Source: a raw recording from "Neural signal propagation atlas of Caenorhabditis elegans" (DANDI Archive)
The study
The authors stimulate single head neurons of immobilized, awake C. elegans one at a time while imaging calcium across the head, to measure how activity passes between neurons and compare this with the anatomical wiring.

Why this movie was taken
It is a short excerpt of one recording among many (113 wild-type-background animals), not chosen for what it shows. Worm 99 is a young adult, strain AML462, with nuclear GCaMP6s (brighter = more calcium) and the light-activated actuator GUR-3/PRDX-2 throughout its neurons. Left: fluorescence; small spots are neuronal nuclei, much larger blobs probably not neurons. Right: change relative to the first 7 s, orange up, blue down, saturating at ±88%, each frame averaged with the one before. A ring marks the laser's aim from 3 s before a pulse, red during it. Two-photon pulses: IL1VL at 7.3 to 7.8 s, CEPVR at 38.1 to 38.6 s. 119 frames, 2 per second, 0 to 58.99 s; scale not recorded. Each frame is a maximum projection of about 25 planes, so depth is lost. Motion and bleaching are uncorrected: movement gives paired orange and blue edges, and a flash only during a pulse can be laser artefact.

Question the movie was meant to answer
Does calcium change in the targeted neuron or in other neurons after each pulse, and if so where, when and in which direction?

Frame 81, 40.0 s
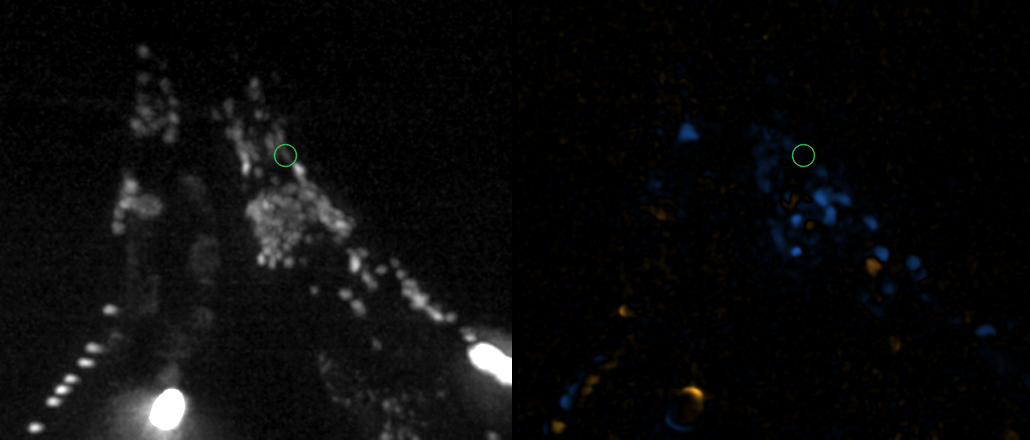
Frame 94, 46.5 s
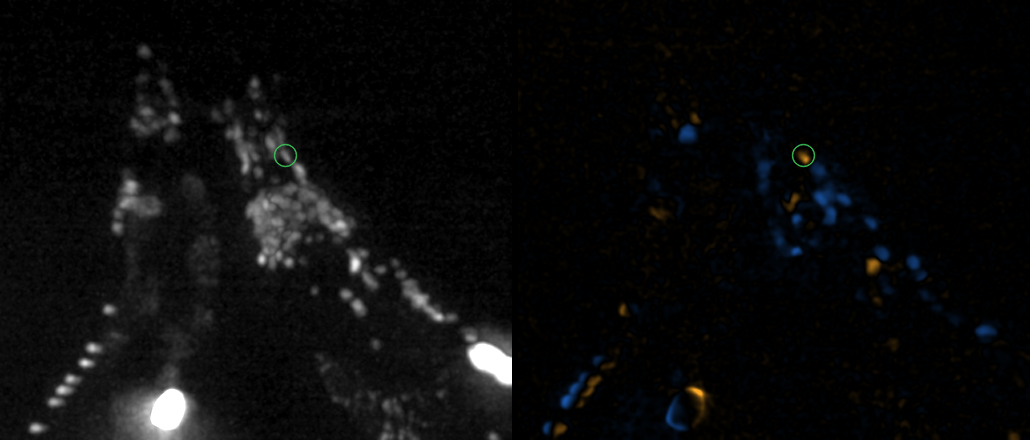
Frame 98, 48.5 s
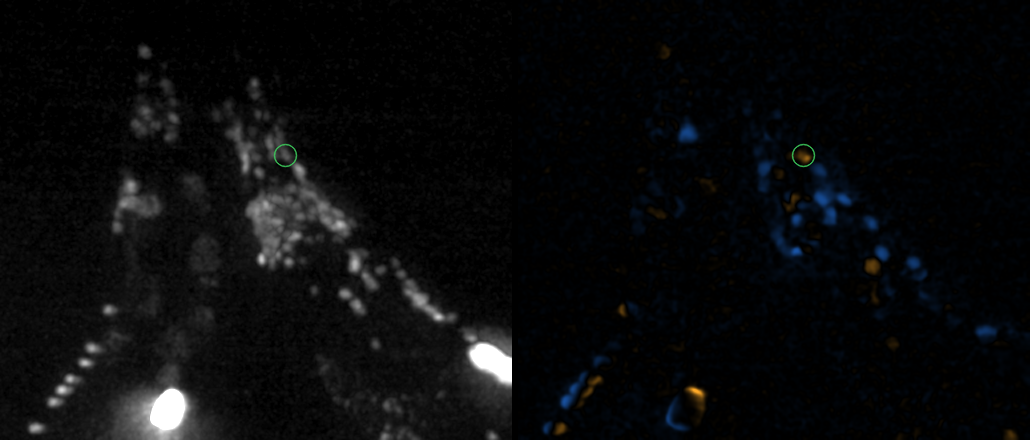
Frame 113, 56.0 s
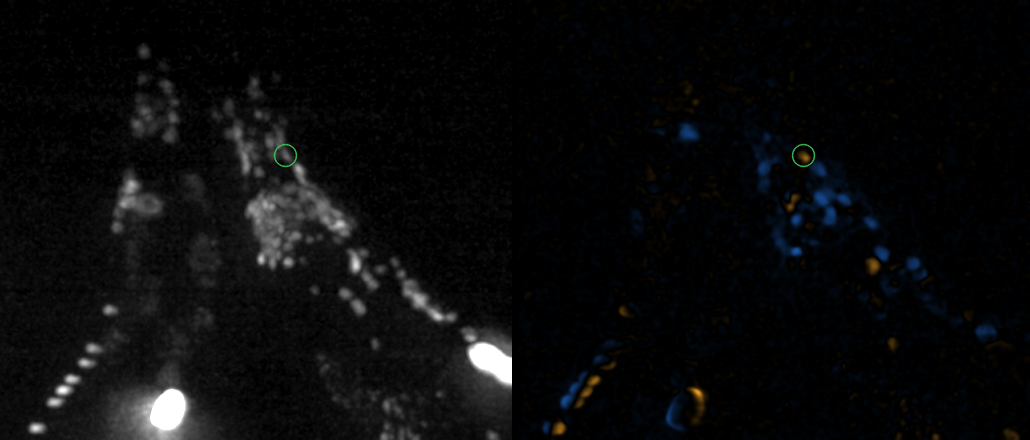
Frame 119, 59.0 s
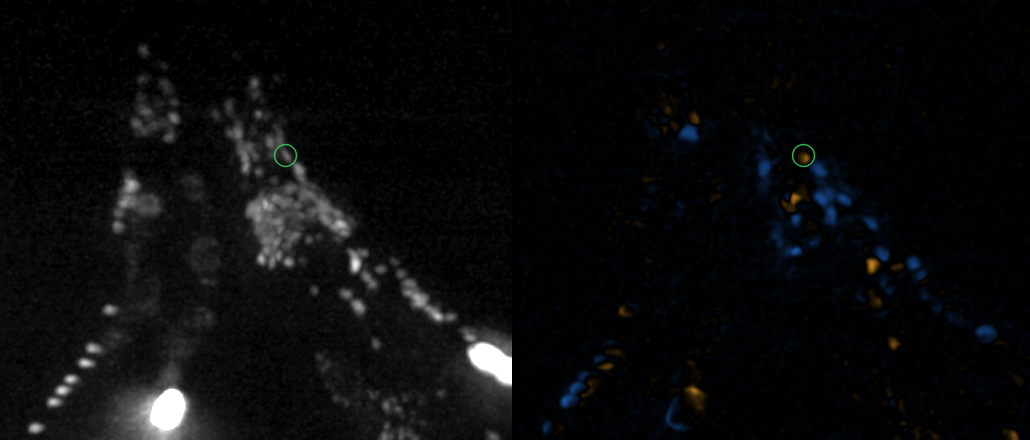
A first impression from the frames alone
CEPVR calcium rises about four seconds after its pulse, then holds a plateau to the end. Seen: CEPVR is flat for 38 s, flashes during the pulse, is back at baseline by 39.0 s and lifts from about 42.5 s. It reaches about 75 to 80% and is still about 60% up at 59 s, with no matching displaced edge. Known: CEP neurons are dopaminergic mechanosensors and can hold raised calcium for minutes on food. Inference: the delay and hold suggest a slow GUR-3/PRDX-2 build-up that crosses a threshold into a self-sustained state. Re-entrant network drive or spontaneous activation would look the same in one trial.

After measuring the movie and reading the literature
A stimulated neuron brightens slowly and stays bright
About three seconds after a half-second laser pulse aimed at one worm neuron (CEPVR), the signal from that cell alone roughly doubled and stayed high for the 17 seconds left in the clip; in one trial, the cause cannot be settled.

Missing first: there is one CEPVR pulse, with no sham aim, no actuator-free animal and no change of pulse energy. Cause and mechanism are therefore untested.

Seen: the nucleus under the aim is steady for 38 s, flashes for one frame with light that scatters around the spot, returns to or below baseline, then climbs from about 41.8 s (bootstrap 41.3-43.1 s) and stays up to the clip's end. The rise is 59-69% at neutral positions and 103% at the best pixel. It ranks first of 121 spots in the head; in the earlier analysis it was the only one of 106 to gain over 25% after the pulse. Lateral movement is at most 0.2 px and there is no displaced edge. The silent gap is less secure than the rise: a fit without delay is only 20-35% worse in squared error.

Could processing create it? Averaging affects only the right panel; I measured the left. The depth projection cannot exclude another nucleus above or below, or a shift in depth. The excerpt hides CEPVR's earlier history and when the rise ends, so 'plateau' means at least 17 s with a slight sag.

Does it repeat? At the ring centre, 2 of 7 other targets show a delayed lasting rise: an unidentified neuron, clearly, and SAADL, weakly, since 9 of 53 spots in its movie rise too. AIYR is lasting but immediate, MI immediate and brief, and ASHR, AVER and AVEL show little or nothing that lasts; IL1VL in this worm does not respond. My first analysis counted AVEL because it picked the best pixel; that is withdrawn.

The most likely reading is a slow autoresponse to the actuator (about 65%, inferred). GUR-3/PRDX-2 is proposed to act through reactive oxygen and second messengers, and native light responses last 10-30 s. Against a peculiar delay, the TWISP paper likens the actuator's rise times to odour responses. Spontaneous firing (about 13%) and network drive (about 10%) remain; the neighbouring nucleus dims as CEPVR brightens (correlation -0.76), though its decline began before the pulse. The self-sustained state is only a possibility (about 6%).

The nearest paper is the source itself, which requires an autoresponse, says it varies, and leaves it off the main map; I found no CEPVR time course in its text. What remains new is one trial's time course. Latencies of all autoresponses in the released data would say whether CEP cells differ.

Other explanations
1) Spontaneous activation near the pulse (about 13%): against it, CEPVR is flat for 38 s and is the sole riser of 121 ROIs. For it, there is only one trial, only 59 s, and rises over 50% are found in 4-14 ROIs of the other five movies. 2) Network drive or disinhibition (about 10%): nuclei at (299, 169) and (246, 166) fall by 29% each, one right next to CEPVR, and the first correlates at -0.76 with it after the pulse. Its fall steepens around 36 s (a break at the pulse fits nearly as well: squared error 3000 vs 2991); the other was already falling from about 20 s. This speaks against a trigger but does not exclude one. 3) Threshold crossing into a self-sustained CEPVR state (about 6%): fits the shape, but no test separates it from slow actuator kinetics. 4) Laser heating or damage, or a depth shift (about 4%): lateral shift is at most 0.2 px and neighbours do not brighten, but depth is lost and there is no actuator-free control. 5) Wrong identity in projection (about 2%): another nucleus above or below the aim would look the same.

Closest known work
Nearest: PMC10632145 (opened): same dataset, autoresponses required and known to vary; the text gives no CEPVR trace or latency. What is left as new is only the time course of one CEPVR trial. PMC11228852 TWISP (opened, passages): same strain; says GUR-3/PRDX-2 is proposed to act through reactive oxygen and second messengers, mechanism unknown, and, against a special delay, that GUR-3 calcium transients have rise and fall times similar to odour responses. PMC9521893 (opened, passages): native light responses of I2 last 10-15 s and of PHA about 30 s; same receptor system in I2, but endogenous expression and whole-field light, and PHA responds without needing PRDX-2. PMC4408612 (Bhatla and Horvitz; not in the open collection). PMC5370180 (abstract only): touch-dependent dopamine signalling, no optogenetic plateau. Searches in checks found no paper on a self-sustained CEPVR state.

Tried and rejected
Withdrawn from my first draft: AVEL as a repeat. It came from choosing the fastest-rising pixel within 8 px; the neutral ring-centre measure gives -0.30 and -0.12. AVER's slow climb likewise shrinks to 0.12. I also withdraw the argument that AVEL's decay speaks against bistability. The IL1VL trace of a check and its nearest ROI in a check are the drawn ring; the ring-interior trace shows no response. Movement into the spot rejected. Head-wide change at 42 s rejected. The second sham-window positive is the drawn ring. For MI, SAADL, AVER and AVEL the nearest neutral ROI lies 7-12 px off centre, so those ranks are uninformative and the ring-centre values are used.

